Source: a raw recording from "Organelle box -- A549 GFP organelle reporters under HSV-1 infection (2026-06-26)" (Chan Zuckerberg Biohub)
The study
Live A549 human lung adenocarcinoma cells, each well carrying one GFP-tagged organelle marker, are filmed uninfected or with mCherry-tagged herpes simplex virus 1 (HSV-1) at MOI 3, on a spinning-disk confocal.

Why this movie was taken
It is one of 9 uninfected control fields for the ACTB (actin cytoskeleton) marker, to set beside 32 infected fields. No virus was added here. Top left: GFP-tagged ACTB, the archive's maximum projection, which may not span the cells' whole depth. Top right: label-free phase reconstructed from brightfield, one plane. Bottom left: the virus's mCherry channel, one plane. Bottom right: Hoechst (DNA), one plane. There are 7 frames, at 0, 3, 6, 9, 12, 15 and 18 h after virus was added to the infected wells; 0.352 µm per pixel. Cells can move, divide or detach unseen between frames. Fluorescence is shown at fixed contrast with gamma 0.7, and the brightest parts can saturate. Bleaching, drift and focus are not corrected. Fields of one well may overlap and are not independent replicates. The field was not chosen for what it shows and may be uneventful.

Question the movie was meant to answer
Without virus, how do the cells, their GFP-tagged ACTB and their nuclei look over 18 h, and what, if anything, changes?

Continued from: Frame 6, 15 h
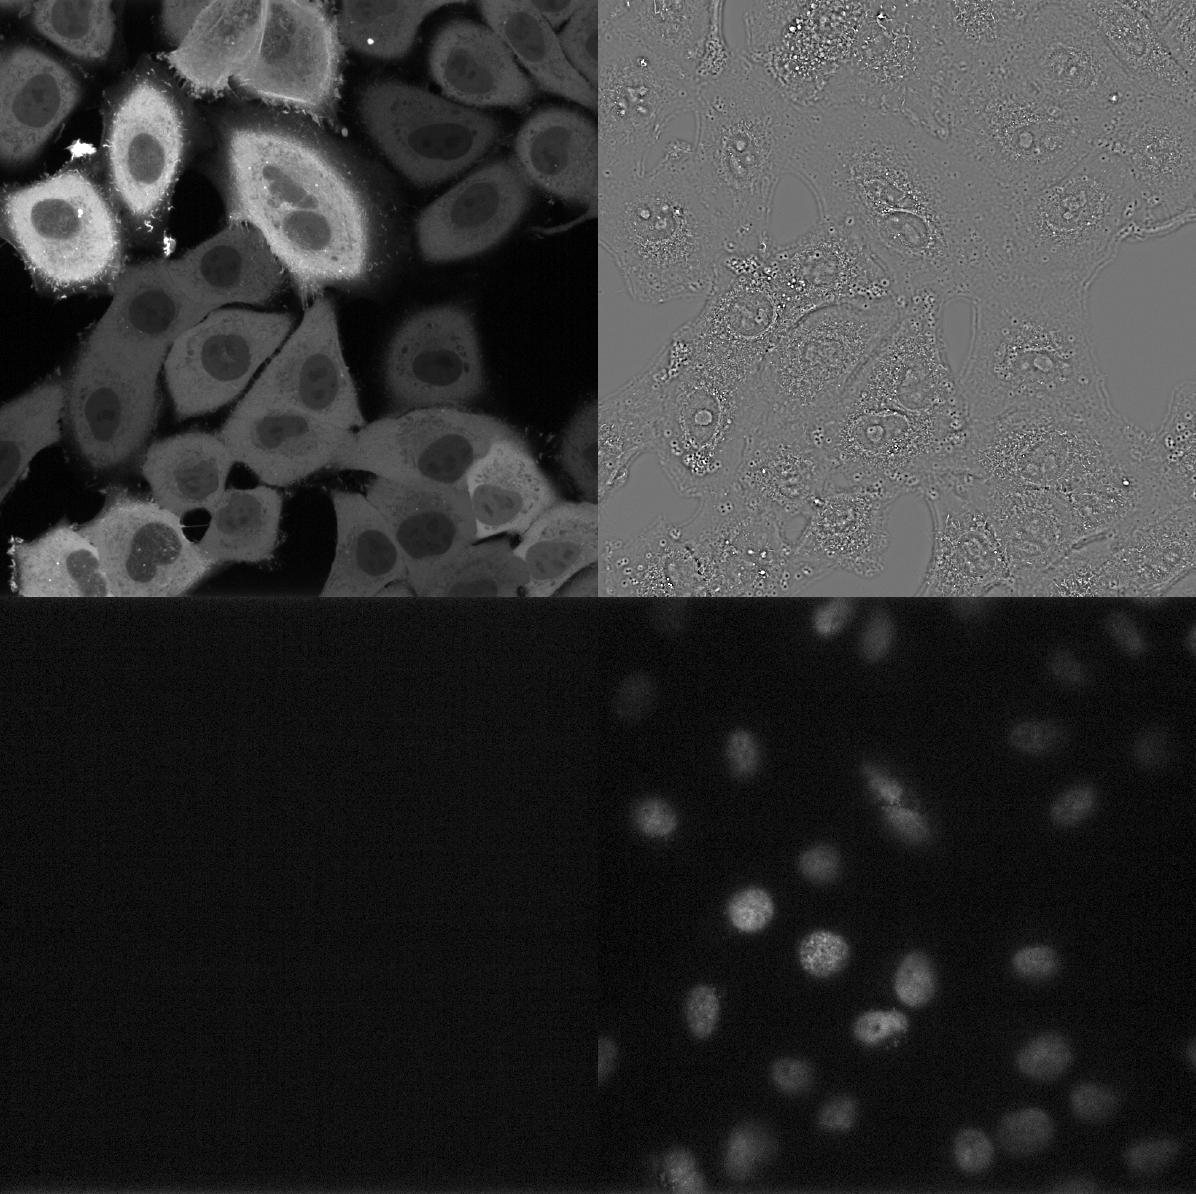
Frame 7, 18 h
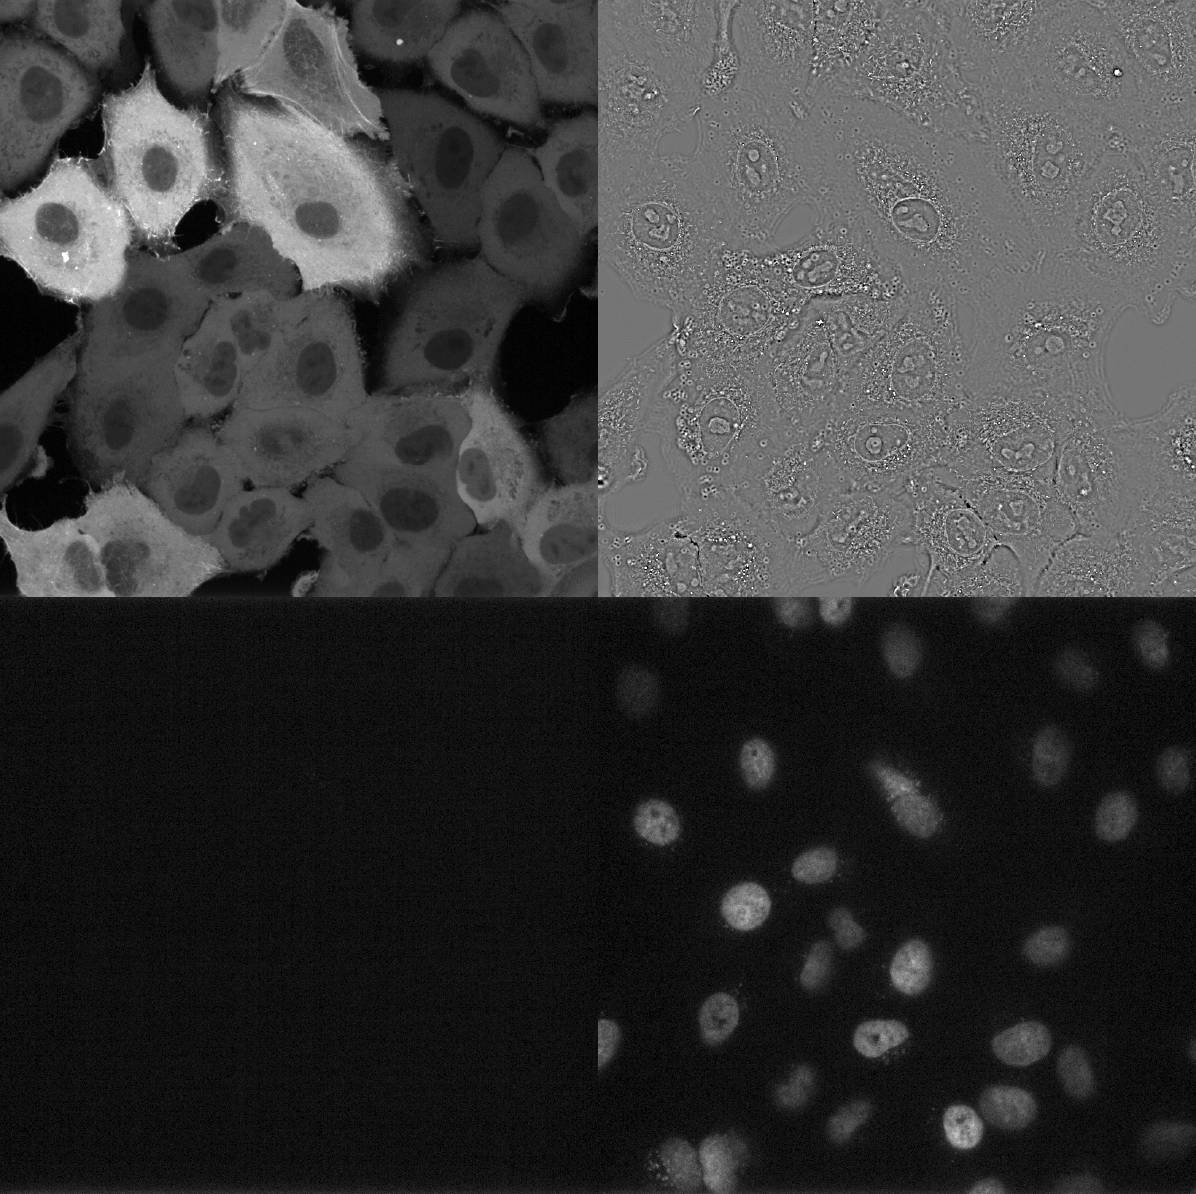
The island cells have kept dividing and are knitting into a nearly continuous sheet; by phase, cells now cover close to 90% of the field, up from about 65% at 0 h. The granular nucleus flagged at 15 h as likely prophase has been replaced by two smaller, lobed nuclei in the same place, so that cell most likely divided between frames. Both already show nucleoli in phase, so nuclear re-formation is well advanced.

The daughters below the island have spread and closed the holes beside them, probably as lamellae advanced until they met and formed contacts. Their nuclei, rounded at 15 h, are now lobed, so lobing here is not only a brief stage straight after division.

The left-hand sisters' GFP-rich bodies now reach each other, with filopodia-fringed edges; phase shows their spread area little changed, so part of this broadening may come from projection depth. One upper daughter now carries long GFP-ACTB cables along its edge, suggesting tension.

In the large bright cell that appeared to hold two nuclei, GFP-ACTB now outlines only the round one. The streaked, granular Hoechst beside it lies where the cell's own irregular nucleus has been since 9 h, so it is probably that nucleus out of the GFP-sampled depth rather than engulfed debris; overlap and fusion remain possible.

mCherry stays empty. Over 18 h, ruffling, migration, division and lobed nuclei all arise without virus.

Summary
These A549 cells crawl, spread and divide by cycling β-actin between a soluble pool and filaments. GFP-ACTB stayed mostly diffuse and weaker in nuclei, while ruffles, filopodia-like protrusions and occasional cables formed and dissolved at the edges. At 0 h, spread cells formed small islands. By 6 h, the large domed cell had become a spindle, and the bright left-hand cell had most likely divided. At 9 h, its presumed daughters were pulling apart, with intense ruffles at the ends of their contact. The spindle cell migrated upward and probably divided by 12 h, as did up to three other cells to the right. Further replacements of one nucleus by two smaller ones appeared below the island by 15 h and within it by 18 h, making about seven presumed divisions. Meanwhile, lamellae met and gaps closed: by phase, cell cover rose from about 65% to 88%. Migration, spreading and proliferation probably all contributed. One likely prophase nucleus was seen at 15 h but no metaphase or anaphase, as can happen when a short mitosis is sampled every 3 h; another control field of this well does show mitotic figures.

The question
The movie largely answers it for this field. Without virus, cells remained adherent, and no lasting collapse or general reorganisation of GFP-ACTB was visible: compare 0, 9 and 18 h. What changed was cell shape, position, contact and number. Two other control fields of the well also filled in, whereas in one infected field cells retracted and rounded, Hoechst moved to the nuclear rim and mCherry rose. Here nuclei stayed mostly interphase-like, with several notched or lobed; Hoechst brightness varied, partly with focus, and mCherry held no cell-associated signal. The 6, 9, 12 and 18 h frames best show presumed division, ruffling and gap closure. Apparent compaction in GFP at 15 h is not matched in phase, so it should not be read as rounding. Thus none of these changes alone would indicate infection. Divisions and cell identities remain inferred, stress fibres may lie outside the projection, and one field cannot give the normal range.

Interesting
1. One bright cell appears to contain two nuclei at 15 h, with a curved boundary around one. At 18 h, GFP outlines only that one beside streaked Hoechst. Cell-in-cell entry, fusion or overlap could explain this. The streaked nucleus is probably the original cell's own, already irregular at 9 h, which weakens the idea of a degenerating engulfed cell. Entosis typically shows a crescent-shaped outer nucleus and a wide vacuole around the inner cell [PMC7563411]; neither is clear here. Confidence is low; z-stacks with membrane and lysosome markers would test it.

2. An island nucleus notched at 9 h was round and granular, without distinct nucleoli, at 15 h, then replaced by two lobed nuclei at 18 h. The daughters below the island went from rounded nuclei at 15 h to lobed at 18 h, so incomplete reassembly after mitosis is not enough to explain lobing. Specks of Hoechst also lie beside some nuclei. Segregation errors, Hoechst or light stress, or a trait of these cells are possible. The shapes are clear, the cause uncertain; image lamin and histone every few minutes, varying dye and light dose.

3. Intense actin clumps mark the sisters' contact at 9 h, and others lie outside their GFP-rich bodies at 15 h. Phase shows thin lamellae reaching the later clumps, so they are probably edge ruffles rather than torn fragments. Confidence is moderate; fast imaging with membrane and F-actin probes would test it.

